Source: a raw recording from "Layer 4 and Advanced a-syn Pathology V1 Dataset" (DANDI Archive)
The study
Alpha-synuclein preformed fibrils, which seed Lewy-like aggregates, were injected into mouse primary visual cortex (V1), and neuronal calcium was imaged there in vivo: layer 4 in Scnn1a-Cre:GCaMP8s mice 3-6 months later, and Thy1-jRGECO1a mice at an advanced stage.

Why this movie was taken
It is one of many runs, with visual stimulation or of spontaneous activity, collected to follow activity in V1. Live mouse 1303, 3 months after injection; fibrils or control is not stated. DG is read as drifting gratings; stimulus times are not stored. Two-photon imaging of GCaMP8s, mainly in layer 4 excitatory neurons; it brightens when they fire and does not label aggregates. Left: fluorescence, fixed contrast. Right: same field, dF/F against each pixel's 30th percentile in this clip, black 0% to white +51%; dim pixels are damped, fine speckle is noise and embossed edges are motion. Raw frames 602-1201 of 1500 (10 Hz), 4 averaged per frame: 150 frames, 0.4 s apart, 0-59.6 s on the clip's clock, so brief events are blurred. Rigidly aligned, smoothed and downsized; bleaching not corrected. Scale not recorded; orientation may be rotated or mirrored.

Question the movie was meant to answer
Which cells, if any, change in fluorescence during this part of the run, when, and are changes shared or separate?

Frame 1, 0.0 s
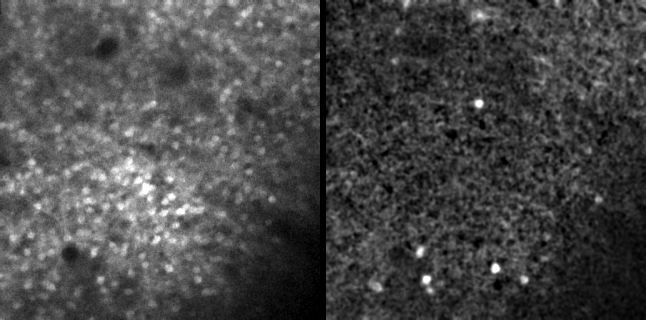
Excitatory neurons, mainly of layer 4, fill this patch of primary visual cortex, packed as small somata in a haze of labelled dendrites and axons. Layer 4 is the main target of visual input from the thalamus, and its cells pass that drive to other layers. When a neuron spikes, calcium enters through voltage-gated channels, binds GCaMP8s and brightens the cell; pumps and buffers then clear it. In healthy mouse V1, gratings typically recruit sparse subsets of cells tuned to orientation or direction. The run can show which neurons fire and whether they fire together. Fibril-seeded aggregates could alter this, but they are unlabelled and this mouse's treatment is not stated.

At this moment activity is sparse. About half a dozen compact, soma-sized spots stand well above their own baselines, including one isolated neuron and a loose group beyond the densest bright patch, one of them close to a dark, unlabelled profile that is probably a blood vessel. Most neurons, including many in that bright patch, stay near baseline, so their resting brightness probably reflects indicator level, focus or illumination more than current firing. One frame cannot tell whether the active cells share an input or merely coincide, or whether a grating is on.

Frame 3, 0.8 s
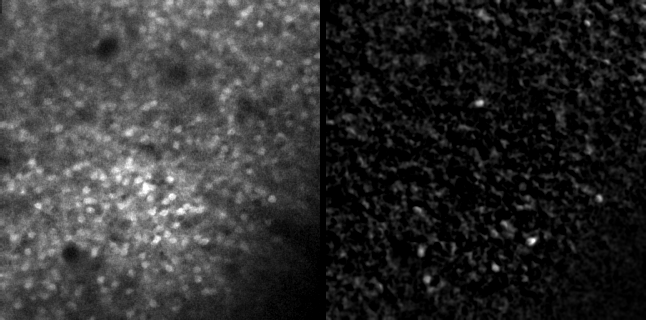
The neurons active at the start are mostly winding down while at least one other neuron becomes active, so firing is shifting between cells rather than rising or falling in step. The isolated neuron, the cell beside the probable vessel and two others in the loose group fade over 0.8 s, and a fainter group member has returned close to baseline. Their spiking has probably slowed or stopped, letting pumps and buffers clear calcium from GCaMP8s. A neuron at the edge of the bright patch, quiet at first, is active by 0.4 s and still bright at 0.8 s; another, farther out toward the dim margin, holds its modest signal.

The surrounding neuropil haze also drops across the whole field. That could reflect less shared dendritic and axonal activity, but the streaked texture points to tissue motion or a focus shift, which may exaggerate the fading. The neuron that rises against this drop is the clearest sign of separate activity.

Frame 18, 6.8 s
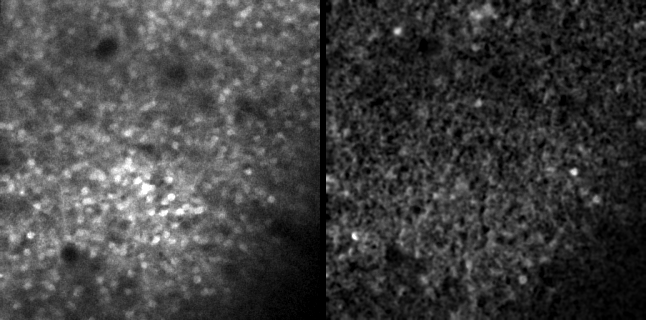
Firing passes from one small set of neurons to another, with some cells active together and others on their own schedule. The loose group beyond the bright patch, including the cell by the probable vessel, dims by 1.6 s, is bright together again at 2.4-2.8 s, thins out by 4.0 s and is largely quiet by 4.8 s, as expected if its cells briefly shared input. The isolated neuron outlasts most of them, standing out most at 4.0-4.4 s, then weak by 4.8 s.

Different cells follow: one near the upper dark profile is bright by 5.6 s and still active at 6.8 s, when a neuron on the opposite side of the bright patch from the dim margin joins it. A third, toward that margin, was moderately active at 4.0 s and is brighter now.

The haze dips further at 1.6 s and recovers by 2.4 s along with the group. The tissue jitters sideways until then, so the dip is probably partly movement, although a second bout of firing would look the same. Without stimulus times, gratings and spontaneous activity both remain possible drivers.

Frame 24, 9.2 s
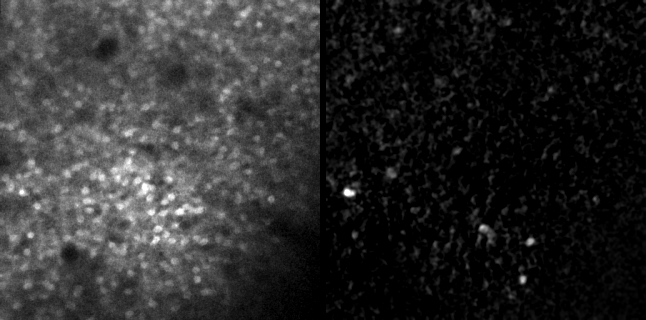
A brief, partly shared wave of activity passes through the patch, with individual neurons keeping their own timing inside it. A neuron on the far side of the bright patch from the dim margin is quiet at 6.8 s, strongly active by 7.2 s and still bright at 9.2 s. GCaMP8s usually decays faster than this, so the cell probably keeps spiking. Another, well below the bright patch toward the dim margin, leaps to about 80% above its local baseline at 7.6-8.0 s, probably a spike burst, then decays by more than half by 9.2 s. More scattered cells join, and the neuropil haze peaks near 8.0 s, as expected if local axons and dendrites shared a burst of input.

The three neurons active at 6.8 s decline after 8.0 s, while two different cells on the lower side of the bright patch climb from 8.4 s to about a third above local baseline at 8.8-9.2 s. Their late rise against the sinking haze supports separate recruitment. The embossed texture reflects a small, steady tissue offset, and the patch does not move further as the haze falls. Fading shared input is therefore the likelier cause of most of the decline.

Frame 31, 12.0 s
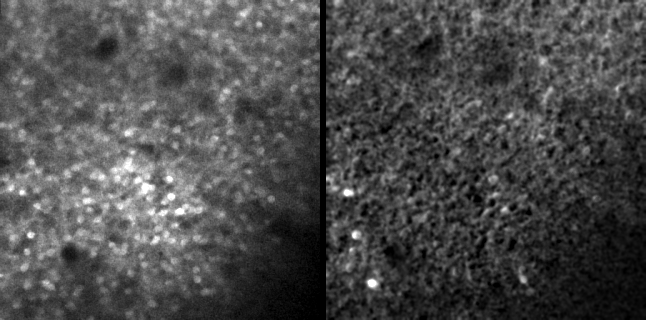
One neuron keeps firing on its own while the rest of the patch goes quiet and then recovers. The cell on the far side of the bright patch from the dim margin, active since about 7.2 s, is still strong at 12.0 s. It stays bright even as the haze nearly vanishes at 10.0 s, so shared motion cannot explain its signal. Nearly 5 s of elevated calcium supports continued or repeated spiking. The two late-recruited neurons on the lower side of the bright patch instead fade by 10.0 s, while the cell well below it, which burst at 7.6-8.0 s, lingers at a modest level, with slow clearance or occasional spikes.

Two cells that were already active around 8 s then fire again on either side of the lower dark profile. One is bright by 10.8 s, dips at 11.6 s and peaks at 12.0 s, while the other becomes clearly bright only by 12.0 s. They overlap but do not rise together.

The haze returns from 10.4 s, dips at 11.6 s, then jumps field-wide. Shared neuropil input, perhaps from a grating or arousal, could do this, but the embossed texture suggests movement contributes to the final jump.

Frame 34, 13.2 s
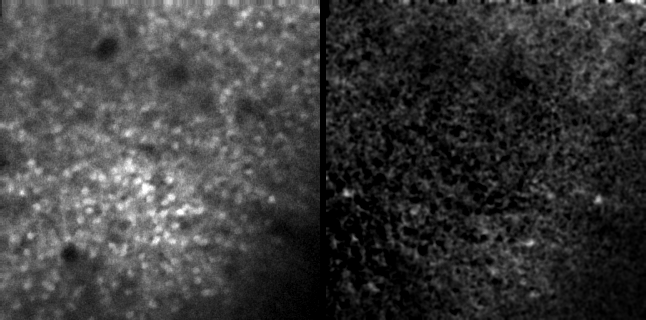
The neurons that dominated a second ago are falling silent one after another, while others closer to the dim margin take over. The upper cell beside the lower dark profile is already fading at 12.4 s. Its neighbour declines steadily from 12.0 s and is nearly gone by 13.2 s. The long-active neuron keeps most of its signal through 12.8 s, drops by about a third at 13.2 s, and is still visible. The staggered order suggests each cell stopped spiking at its own time, with calcium then cleared. The long-active neuron's bout has therefore lasted about 6 s.

A neuron at the dim margin, barely visible at 12.4 s, stands out by 12.8-13.2 s, and another at the lower side of the bright patch joins it at 12.8 s. Both hold while the haze sinks, so they were probably recruited separately. A cell within the patch brightens only briefly at 12.8 s.

The haze falls most around the fading cells at 13.2 s, just as fine cell outlines blur and the field edge shifts, so movement or focus probably exaggerates their final drop.

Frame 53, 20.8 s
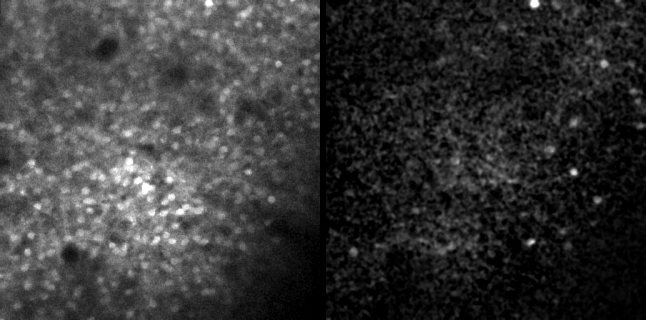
The patch passes through a near-silent spell, then becomes active again, with some of the same neurons firing once more. At 14.4 s the dim-margin neuron is still active and another, a little nearer the bright patch, has joined it. The second peaks near 15 s; the first fades by 15.6 s and the second is only a trace at 16.8 s, when almost no cell stands out. The haze is low from 15.2 to 16.8 s. The cells stay sharp and in place during this lull, so reduced shared input explains it better than a focus shift.

The haze returns unevenly: at 17.6 s it rises first on the side around the second neuron and beyond it, then spreads by 18.4 s, when several neurons are active. The second neuron climbs to a strong peak at 19.6 s, probably a spike burst, then partly decays. The dim-margin cell rejoins at 19.6 s, while a neighbour already bright at 18.4 s wanes by 20.8 s as others appear. So recovery is shared, but its timing is regional and cell by cell. A very bright cell at the field edge rises from 17.6 s and persists; movement into view may contribute. Repeated recruitment suggests shared tuning or recurrent input, but does not identify a stimulus.

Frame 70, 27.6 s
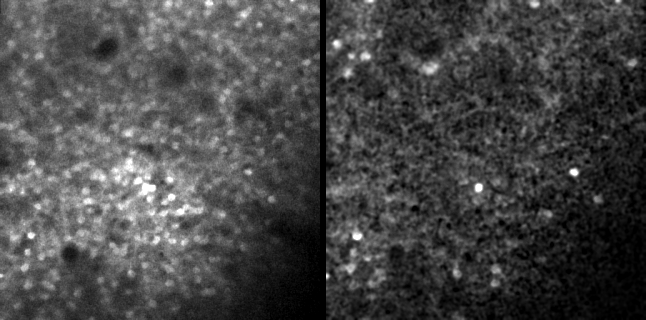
The patch falls almost silent again, then different neurons recruit in stages rather than the same set resuming together. The haze collapses by 21.2 s, and by 22.0 s nearly every cell active at 20.8 s has faded. The somata stay sharp and in place, so weaker shared input is likelier than a focus shift. A brief, mostly diffuse recovery peaks near 24.0 s, strongest on the side away from the dim margin, and subsides by 25.2 s.

A neuron in the core of the bright patch, moderately active at 23.2 s, becomes intense by 26.0 s and stays so at 27.6 s. That fits a spike burst, with continued firing or slow calcium clearance sustaining the signal. Several cells around the upper dark profile also switch on between 25.6 and 26.4 s; most persist and another joins, so they may share input. The haze is highest around them first. The spot bordering that profile rises without any tissue shift, so it is probably a firing cell too.

By 27.6 s a neuron beside the lower dark profile, only weakly active earlier, is strong, and a neuron toward the dim margin fires again after about 2 quiet seconds. The haze rises too, but these somata far exceed it.

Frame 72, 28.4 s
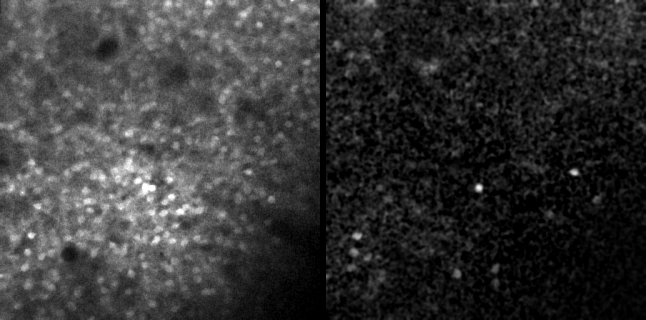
Most of the recruited neurons wind down together, but each fades by a different amount, so the burst is ending cell by cell within a shared decline. The group around the upper dark profile weakens first, already dimmer at 28.0 s and only a trace by 28.4 s. The neuron beside the lower dark profile and the one toward the dim margin stay strong through 28.0 s, then drop clearly within 0.4 s. That pace is plausible for calcium clearing from GCaMP8s once spiking slows. The core neuron dims least and still stands out, so it has been elevated for more than 2 s, probably with some continued spiking.

One small neuron next to the cell by the lower dark profile goes the other way: faint at 27.6 s, it brightens by 28.0 s and remains visible as its neighbour fades, suggesting separate recruitment.

The haze sinks in two steps, from about 12% above its baseline at 27.6 s to about 4% at 28.4 s. Cells stay sharp and in place throughout, so waning shared input is a better explanation than a focus shift, and the somatic drops are probably real.

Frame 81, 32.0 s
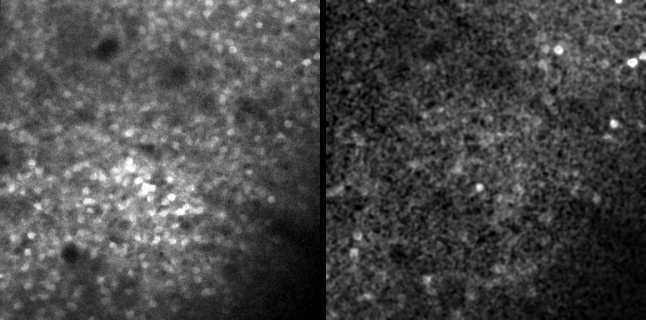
The last active neurons go silent, the patch spends over a second almost quiet, and then a different set fires together. The core neuron drops sharply by 28.8 s, while the cell toward the dim margin holds until then and is gone by 29.6 s. One neuron on the opposite side of the bright patch from that margin, quiet at 28.4 s, is intense at 28.8 s and lost by 29.6 s. That probably reflects a short spike burst, then calcium clearance, separate from its fading neighbours.

From 30.0 to 31.2 s somata and haze are both near their floor. The somata remain sharp and still, so shared drive is probably weak rather than the cells being out of focus.

Between 31.6 and 32.0 s the haze jumps field-wide, most strongly toward the field edge, where several neurons well beyond the bright patch become strong. The core neuron also returns. Such synchrony fits shared input, perhaps visual or arousal-related; in layer 2/3 of mouse V1, neuropil signals are likewise coherent over at least 200 µm and follow gratings (PMC5519560). The active somata far exceed the haze, supporting selective firing within the shared rise.

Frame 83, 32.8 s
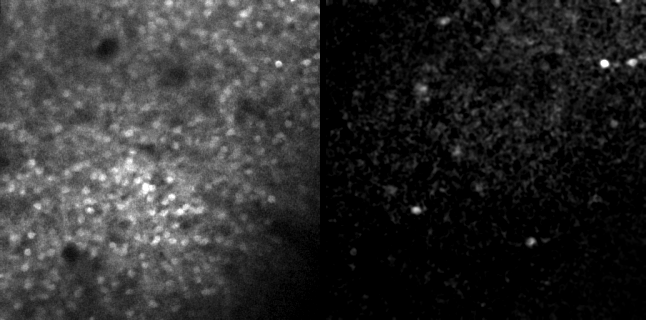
The synchronous burst breaks up within 0.8 s: some of its neurons stop early while others fire just as the shared signal falls. Beyond the bright patch, one neuron that was strong at 32.0 s is gone by 32.4 s, a second fades in steps, and the core neuron drops to a trace. The bright cell near the field edge holds through 32.4 s, then weakens. Spiking has probably slowed at different times in each, leaving pumps to clear the calcium.

Next to that edge cell, a neuron dim at 32.0 s becomes intense by 32.4 s and stays so, also brightening in raw fluorescence. Another on the flank of the bright patch nearer the lower dark profile, the cell that burst at 28.8 s, switches on again at 32.4 s and persists, and one toward the dim margin stands out by 32.8 s. These rises against sinking haze support separate recruitment, perhaps through differently tuned or delayed inputs.

The haze falls most around and below the bright patch and lingers on the far side of the upper dark profile. The tissue stays sharp and nearly still, so input to the neuropil is probably waning unevenly across the patch.

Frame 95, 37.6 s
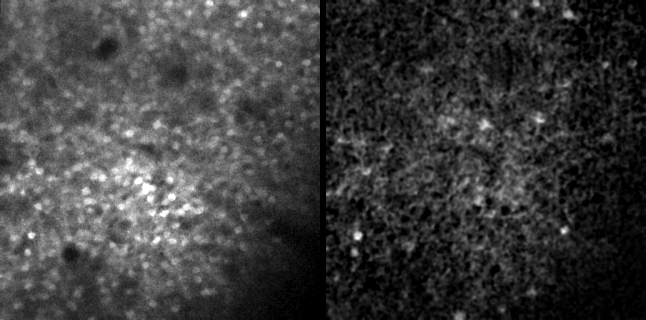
The patch falls nearly silent, then recovers as a relay of small, changing groups rather than as the burst that just ended. The burst's cells are traces by 33.6 s; only the intense neuron near the field edge stands out, and it is almost gone by 34.4 s, when the haze reaches its lowest level so far. Cell outlines stay as sharp and still as at any time, so waning shared input explains this blackout better than a focus shift.

The haze returns at 34.8 s on the side of the lower dark profile and field-wide by 35.2 s, with few neurons above it. A neuron in the core of the bright patch peaks at 36.0 s and weakens by 36.8 s, probably a brief burst followed by calcium clearance. The edge neuron fires again by 36.4 s. Beside the lower dark profile, one neuron is moderate at 36.0 s, quiet at 36.8 s while its close neighbour is active, and both are bright at 37.6 s. These neighbours may share input yet spike on separate schedules.

By 37.6 s cells beyond the bright patch and one toward the dim margin join. The embossed haze suggests motion contributes to its rise, but the strongest somata exceed it.

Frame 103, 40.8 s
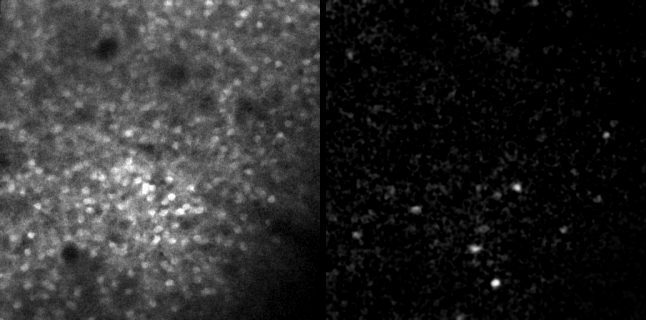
Activity keeps moving between neurons, and several fire through a fall in the shared signal. By 38.0 s the haze collapses and the neuron beside the lower dark profile drops, while the one toward the dim margin is at its strongest, stays bright until 38.8 s and then weakens. The first neuron rebuilds to a second peak at 39.6 s and is weak by 40.8 s, probably a second spike burst. Its value at 37.6 s may be inflated by movement then.

Two core neurons flicker up at 38.8 s. At 39.6 s, as the haze rises, a neuron well below the bright patch fires intensely, brightening in raw fluorescence too, and another toward the dim margin peaks briefly. At 40.0 s, with the haze at its crest, a bright-patch neuron on the flank nearer that margin and a cell farther out switch on strongly; one just below the patch follows by 40.4 s. They overlap but outlast the brief cell.

The haze nearly vanishes at 40.8 s, yet the cell well below and these others still stand out. The tissue is sharp and still, so the shared decline is probably real, and their firing or uncleared calcium is separate from it.

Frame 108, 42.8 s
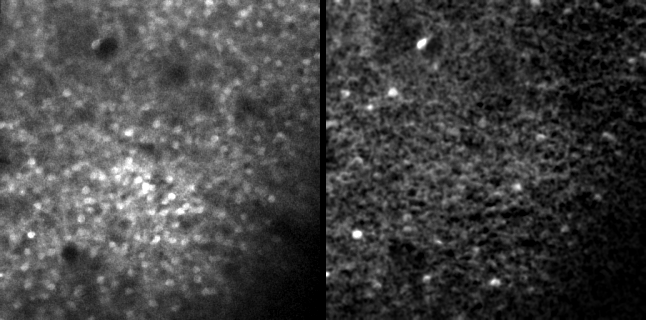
The patch completes its slide into near-silence, then another shared rise recruits a new set of neurons. The cell well below the bright patch lasts longest, still strong at 41.2 s, weaker by 41.6 s and a trace at 42.0 s, consistent with spiking ending and calcium clearing. The haze stays at its floor from 41.2 to 42.0 s while the cells remain sharp, so shared drive is probably weak.

By 42.4 s the haze returns and several cells around the upper dark profile switch on; one fades by 42.8 s while two others strengthen, so recruitment is clustered but not uniform. A neuron near the lower dark profile goes from moderate to intense and brightens in raw fluorescence, probably a spike burst. The cell below the patch also returns. A spot at the rim of the upper profile leaps to about two-thirds above its baseline within 0.4 s at 42.8 s. The haze is embossed because the tissue has shifted, but by much less than a cell's width and hardly at all between 42.4 and 42.8 s. The spot is therefore probably a firing neuron beside the vessel rather than one newly exposed.

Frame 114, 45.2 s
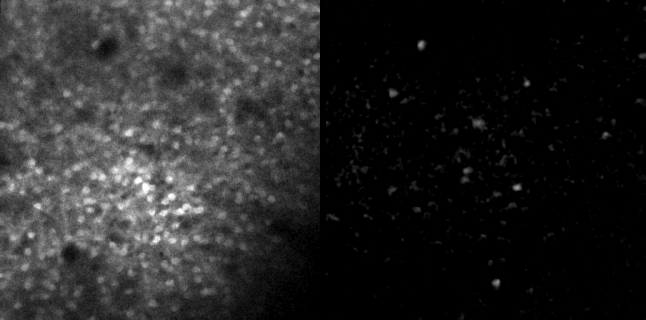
The shared rise turns into a relay: firing passes from the first cells to neurons in the bright patch, then nearly all wind down. The neuron near the lower dark profile, intense at 42.8 s, fades over about 2 s, probably as spiking slows and calcium is cleared. Meanwhile a neuron on the bright patch's flank nearer the dim margin strengthens at 43.2 s and holds through 44.0 s, even as the haze dips at 43.6 s, so its drive is partly its own. Two adjacent core neurons build to a peak at 44.0 s, and another just above them stays clear until 44.8 s. This overlapping but staggered recruitment fits partly shared input with separate tuning or delays.

The spot against the upper profile stays in place, grows slightly through the haze dip to a peak at 43.6 s, then declines steadily. This fast rise and slow fall is the course expected of calcium in a firing neuron.

By 45.2 s the haze collapses, yet weak traces of several somata remain. They are still sharp, so the fall is probably waning shared input, with calcium in those cells not yet cleared.

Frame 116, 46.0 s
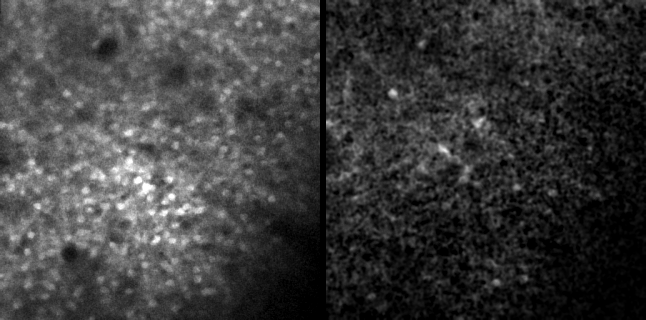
The patch begins another shared recovery, but the last neurons from the previous relay keep winding down through it. From 45.2 to 46.0 s the haze climbs in two steps while three somata fade: the one against the upper dark profile, the one on the bright patch's flank nearer the dim margin, and the one well below the patch. Their decline against a rising haze suggests that they have stopped or slowed spiking and calcium is being cleared, rather than simply moving out of focus.

Outward from the upper dark profile, an isolated neuron goes the other way: weak at 45.2 s and almost lost at 45.6 s, it is clearly bright at 46.0 s, probably firing anew. A cell just above the bright patch also strengthens, less certainly.

An oblique streak appears at the patch's upper border by 46.0 s. It could be an active process or cell, but the shifted field edge and embossed texture make movement a likely contributor, and to the haze jump too.

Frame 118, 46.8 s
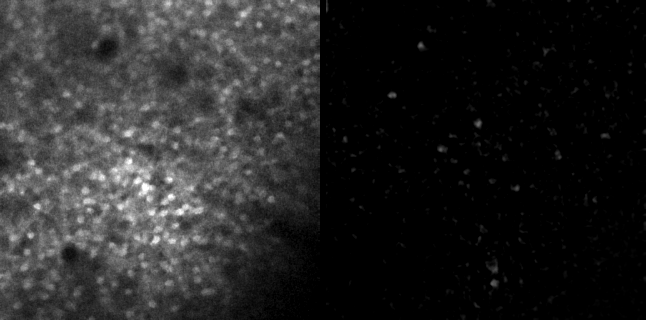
The shared recovery aborts within 0.8 s, and the patch drops back to near-silence with only a few neurons still modestly elevated. The haze falls sharply by 46.4 s and is at its floor by 46.8 s. Weaker shared input could do this, but the tissue shifts sideways between these frames, so movement probably contributes to both the rise and the collapse.

The isolated neuron dims steadily, so its bout was brief or partly exaggerated by the haze. The neuron against the upper dark profile instead stops fading: its signal stays about a quarter above baseline from 45.6 to 46.8 s, even as the haze vanishes. Low continued firing or slow clearance could hold it there. The cell well below the patch also remains visible, and a faint neighbour appears at 46.8 s.

The oblique streak shrinks to a compact, soma-sized spot, and the cell just above the patch also looks rounder, so the streak was more likely a neuron distorted by movement than an active process.

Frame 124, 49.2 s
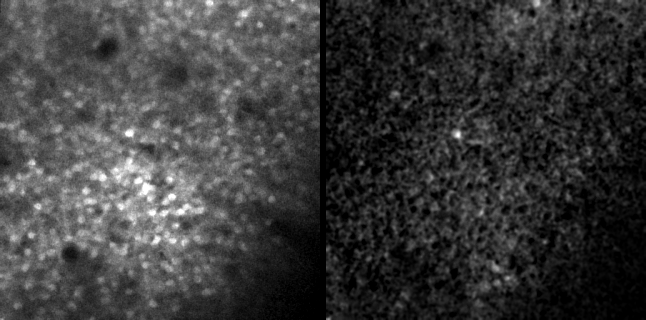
Two neighbouring neurons well below the bright patch fire together and then wind down, before one different cell ignites as the haze surges. The pair's upper member, the faint neighbour at 46.8 s, strengthens by 47.2 s and is intense at 47.6-48.0 s, probably a spike burst. The lower one is more modest but peaks with it, so they may share input. Both hold their brightness as the haze falls at 48.0 s, so focus alone cannot explain them. Stepwise dimming from 48.4 s suggests slowing spikes and calcium clearance. A distant neuron toward the dim margin follows much the same course, bright at 47.6-48.0 s and a trace by 48.8 s.

At 49.2 s a neuron just above the bright patch, quiet at 48.8 s, becomes intense and brightens in raw fluorescence too, probably a new burst. The pair stays weak despite the rising haze, so recruitment is selective. The field edge shifts at the same moment, so movement probably contributes to the haze jump and perhaps to that cell's apparent rise.

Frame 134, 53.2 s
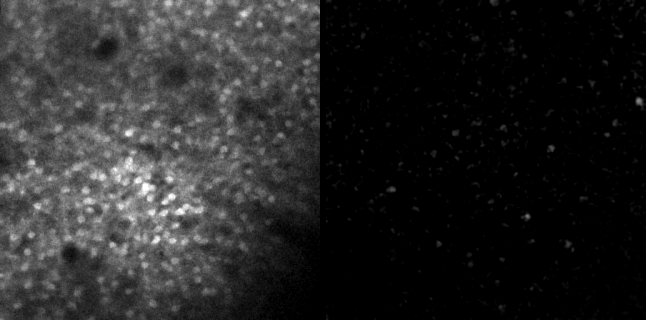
The patch goes quiet, fires a short shared burst, then falls silent again, with neurons at different sites leading each phase. The cell just above the bright patch survives the haze collapse at 50.0 s, so its burst was not simply movement. It dims by 50.4 s, consistent with slowing spikes and calcium clearance. A close neighbour of the earlier pair, well below the patch, switches on by 49.6 s and stays bright through 50.4 s while the haze is low, probably on separate drive.

By 51.2 s the haze surges and several neurons far beyond the patch, toward the field edge, fire together. They include two that also fired together at 32.0 s, so some of this group may share input or tuning. Two adjacent ones fade in parallel through 52.4 s. On the patch's flank toward the dim margin, another neuron switches on one step later, peaks at 51.6 s, and weakens as the haze subsides, so recruitment is again staggered.

At 53.2 s only faint somata and one brighter field-edge cell, which peaked at 52.8 s, remain. Movement probably contributes to the surge at 51.2 s, but the tissue is sharp and still at 53.2 s, so the silence fits waning shared input.

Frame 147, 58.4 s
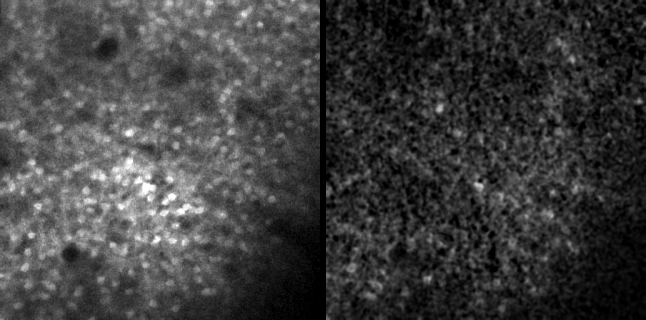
Activity returns as small, changing groups of neurons within field-wide swells that brief collapses separate. By 54.8-55.2 s, neighbouring neurons on the bright patch's flank toward the dim margin are active, along with a few well below the patch; most fade with the haze by 55.6 s. Haze then builds first on the side away from that margin, by 56.0 s, and spreads across the field by 56.8 s. The field-edge cell, weak in between, is strong again then.

From 57.2 to 58.0 s the haze nearly vanishes, yet that edge cell and a neuron on the margin side of the lower dark profile, which peaks at 57.2 s, remain visible, so their calcium signal is not just the shared swing. The lower neuron is lost by 58.4 s as haze returns, probably through slowing spikes and calcium clearance. A neuron between the upper dark profile and the patch instead survives the collapse and strengthens.

A core neuron newly stands out at 58.4 s, with a dark rim beside it that a small tissue shift could produce. Otherwise the tissue is sharp and nearly still through these swings, so they probably reflect mainly shared neuropil input, with uneven timing across the patch.

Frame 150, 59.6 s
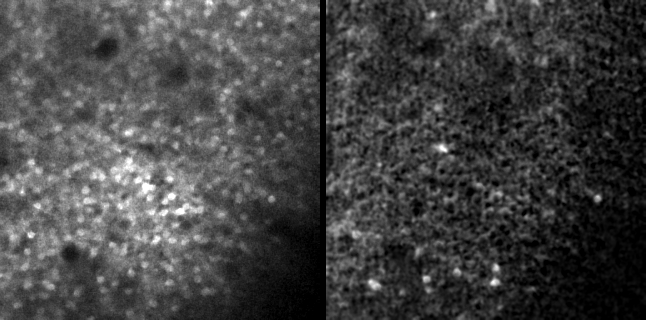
The clip ends with a new set of neurons firing together, several well below the bright patch and one at the dim margin, while the previous active cells wind down. The neuron between the upper dark profile and the patch weakens by 58.8 s. The core neuron holds then as a compact spot without its dark rim, which favours firing over movement, and it weakens only modestly by 59.6 s, when the surrounding haze makes it less distinct.

One cell well below the patch is already clear at 58.8 s. Most others appear at 59.2 s, as the haze jumps with embossed, slightly blurred texture, so movement probably contributes to that onset. By 59.6 s the haze recedes, yet the lower group, including two close neighbours, and the dim-margin neuron brighten further. That supports selective, partly shared input driving real calcium rises. A spot just above the patch also persists, where the streak appeared at 46.0 s; its elongated shape leaves movement possible.

This last swell falls in step with earlier ones: across the clip, haze and the number of active cells tend to rise every 4.0 s, as a repeating stimulus could cause. Without stimulus times that remains a guess.

